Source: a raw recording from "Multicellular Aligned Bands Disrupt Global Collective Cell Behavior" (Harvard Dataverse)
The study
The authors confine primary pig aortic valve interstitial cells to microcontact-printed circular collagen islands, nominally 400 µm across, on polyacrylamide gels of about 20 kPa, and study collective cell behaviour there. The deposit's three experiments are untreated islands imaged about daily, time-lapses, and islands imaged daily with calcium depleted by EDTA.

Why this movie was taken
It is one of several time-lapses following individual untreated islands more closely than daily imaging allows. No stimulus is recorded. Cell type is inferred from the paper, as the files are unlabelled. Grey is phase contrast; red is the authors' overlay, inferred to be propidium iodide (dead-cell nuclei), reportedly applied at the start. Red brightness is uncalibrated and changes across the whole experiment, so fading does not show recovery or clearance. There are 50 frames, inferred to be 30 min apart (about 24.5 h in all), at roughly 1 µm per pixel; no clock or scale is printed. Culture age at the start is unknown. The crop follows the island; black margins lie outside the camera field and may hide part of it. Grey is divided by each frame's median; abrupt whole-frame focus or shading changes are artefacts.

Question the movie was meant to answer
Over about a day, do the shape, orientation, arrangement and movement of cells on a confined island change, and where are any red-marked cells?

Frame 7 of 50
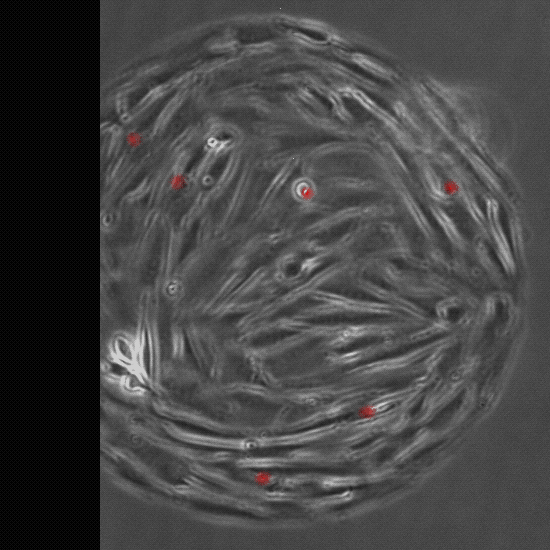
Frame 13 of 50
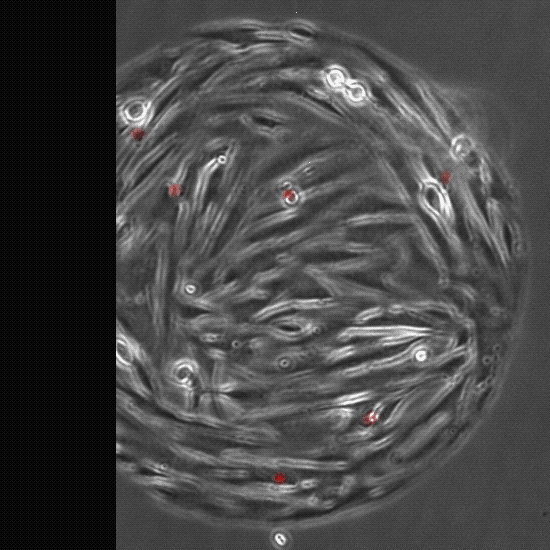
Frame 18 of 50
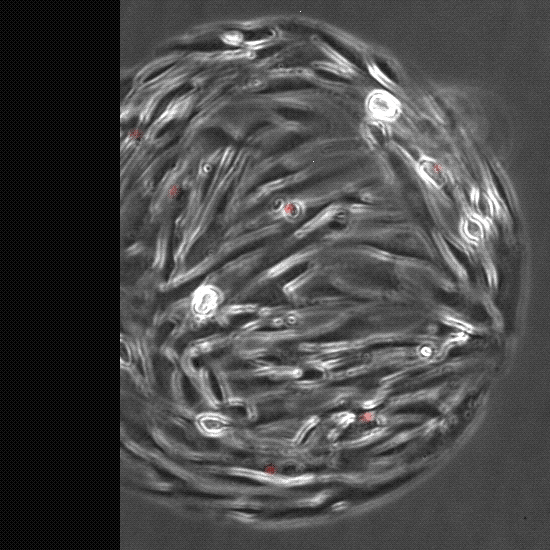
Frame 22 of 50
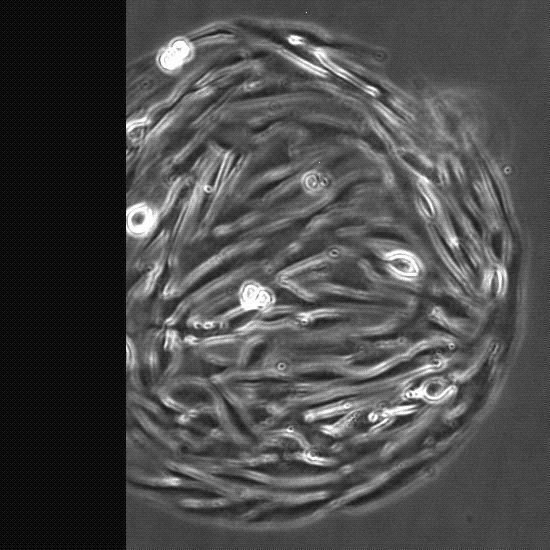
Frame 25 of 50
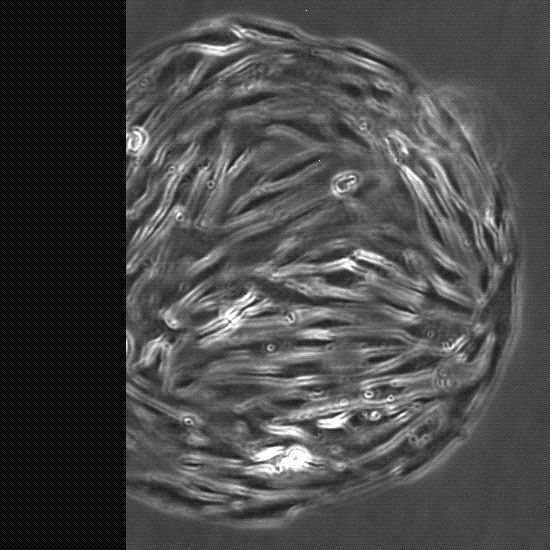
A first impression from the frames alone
A cell stays rounded for many hours at the left defect core, and a second or returning round cell occupies the same place late. An oval cell by the left junction brightens by frame 6 and is followed, partly cut by the field edge, to a round cell in frames 26-38. That is probably one cell rounded for about 16 h, while most rounding cells here flatten within one or two hours. It narrows and shows a process in frames 38-39, then is a hooked dim body in frames 40-41. In frames 44-45 a lens-shaped cell rounds at almost the same place and stays round to frame 48, turning dim and granular by frame 50. Neither gains marker signal, though the dye is insensitive late. Mitotic arrest, poor attachment, a cell perched above the layer, or a defect core that offers no guidance for respreading could all explain it. Recurrence at the same defect points to a local cause, but identity is uncertain.

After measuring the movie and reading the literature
One valve cell apparently stays rounded for hours
On a crowded island of heart-valve cells, one cell appears to stay rounded in one spot for about 17 hours without a visible division, although it was half hidden in the middle of that time, and it sat mostly well away from the defect in the cell pattern that was suspected of holding it there.

Two tests that the idea needs came out against it or undecided. First, the defect. Across frames 5-39 the nearest +1/2 defect lay 50 px or more away in 29 of 35 frames, about two cell widths, and under 25 px in only one. Across the movie, 9 of 77 rounding detections fell within 60 px of such a defect, a fraction of 0.12, the same as random points. Second, identity. The cell is half hidden by the field margin in 13 of 35 frames. A sliver-correlation test did not single it out: 15.5% of control strips were as continuous, with a dip to 0.29 at frames 19-20. By eye the right side of a rounded outline is present in all 13.

What is seen is one cell on one island. It is a compact lens in frames 1-4 and oval by 5-6, and a rounded outline stays within about ten pixels until frame 39. It is whole or nearly whole in frames 5-12 and 26-39, so 6.5 h is direct, and about 17 h holds if there was no swap (about 0.8). Neighbours round beside it and appear to divide; it does not visibly divide. It dims in frame 40, is hooked in 41 and is a mottled patch in 42-43, which could be flattening or collapse. A lens cell rounds at nearly the same spot in frame 44, stays round to 49, and ends granular. Whether it is the same cell is unresolved. During this second event the defect does come close, 3-9 px at frame 49.

The dye does not settle viability: a collapsing rim cell in movie 11-2 gained only about 16 units, against 74-175 for old marks. Cause, adhesion, height and cell-cycle state are untested and cannot be tested in these files.

None of the three other movies shows rounding this long, although the detector would miss a partly hidden cell. All three contain shorter cases, mostly ending in fragments or collapse. Another small round body persists for about 12 frames elsewhere in this same movie, so persistence is not unique to the left site.

My reading is an attached, poorly spread cell in a crowded gap (about 0.45), with mitotic arrest and slow death as live rivals. Rounding outside mitosis after partial loss of adhesion is known (PMC10165398), as is undivided exit after drug arrest (PMC2834648). What remains is the length in one untreated cell. The source paper could not be opened, so its own account is unchecked.

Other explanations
(1) Mitotic arrest ending in slippage or death, about 0.25. For: size like rounding neighbours and no division. Against: untreated, already a compact lens in f1-4, oval for hours. Needs a histone reporter; cannot be run here.
(2) Slow death or a cell perched above the layer, about 0.2. For: dims to a mottled patch; rounded cells in 6-2, 11-2 and 7-1 fragment or collapse. Against: outline kept. Absence of red is not evidence: a collapsing rim cell in 11-2 gained only about 16 units against 74-175 for old marks. Needs a z-stack and a live viability dye; cannot be run.
(3) Different cells taking turns, about 0.2. For: 13 of 35 frames half hidden, correlation 0.29 at f19-20, and sliver continuity within the control range. Against: outline by eye in all 13.
(4) +1/2 defect core holds cells round, about 0.05. The test came out against it: 29 of 35 frames at 50 px or more; 9 of 77 rounding detections within 60 px of a +1/2 (0.12), equal to random (0.12), and 4 of 77 within 40 px (0.05 against 0.06). The six tracks of 6 frames or more have median distance 159 px, random 136; some of those are red-marked or small round bodies. For it: f36 (12-42 px) and the second event at f47-49 (3-33 px), two moments on one island.
Probabilities of 1, 2 and 4 and the best reading concern cause; 3 concerns identity and overlaps them.

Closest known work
Nearest opened: PMC10165398 (passages): interphase cells round after partial loss of adhesion and can respread. Same: rounding outside mitosis. Differs: HeLa, Accutase, about 15 min. Left as new: only the long duration in one untreated valve cell, with cause untested.
PMC2834648 (opened, passages): drug-arrested cells slip out of mitosis undivided. Differs: drug, chromatin marker.
PMC10112887 (opened, passages): simulated extrusion correlates with half-integer defects. Differs: simulation, extrusion.
PMC12247727 (opened, passages): apoptosis about 30% higher at -1/2 and about 33% lower at the head of +1/2 defects in glioma cultures.
PMC8767198 (opened, passages): introduction cites two defects in small discs and defect-linked apoptosis.
Not opened (search text only): PMC10372565, PMC3006339.

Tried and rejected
Measurements against my reading: the continuity correlation was no better than 15.5% of control strips and fell to 0.29 at f19-20; trackers recover the focal cell only in f26-40, not the first half.
Discarded: a check tracker, too lax (54 detections per frame). Automated spans (85 of 92 main tracks last 3 frames or fewer) include debris and broken tracks, so they are lower bounds and not a clean duration distribution. Focal segmentation merges or jumps in f7-25, f28-33 and f40-50, so those positions come from crops. A check shows another small round bright body near (420,350) for about 12 frames in the main movie, not fully resolved as cell or debris; persistence of round bodies is therefore not unique to the left site. Off-island or fixed objects in 11-2 and 7-1 were dropped as controls.
Could the data processing have produced it? Median division and fixed contrast cannot create an oval outline at one place. The moving crop margin hides half the cell in f13-25, which is the main risk; the focus/contrast jump at f25-26 alters its look; 30-min sampling could hide a brief flattening and re-rounding, or a quick division out of plane.

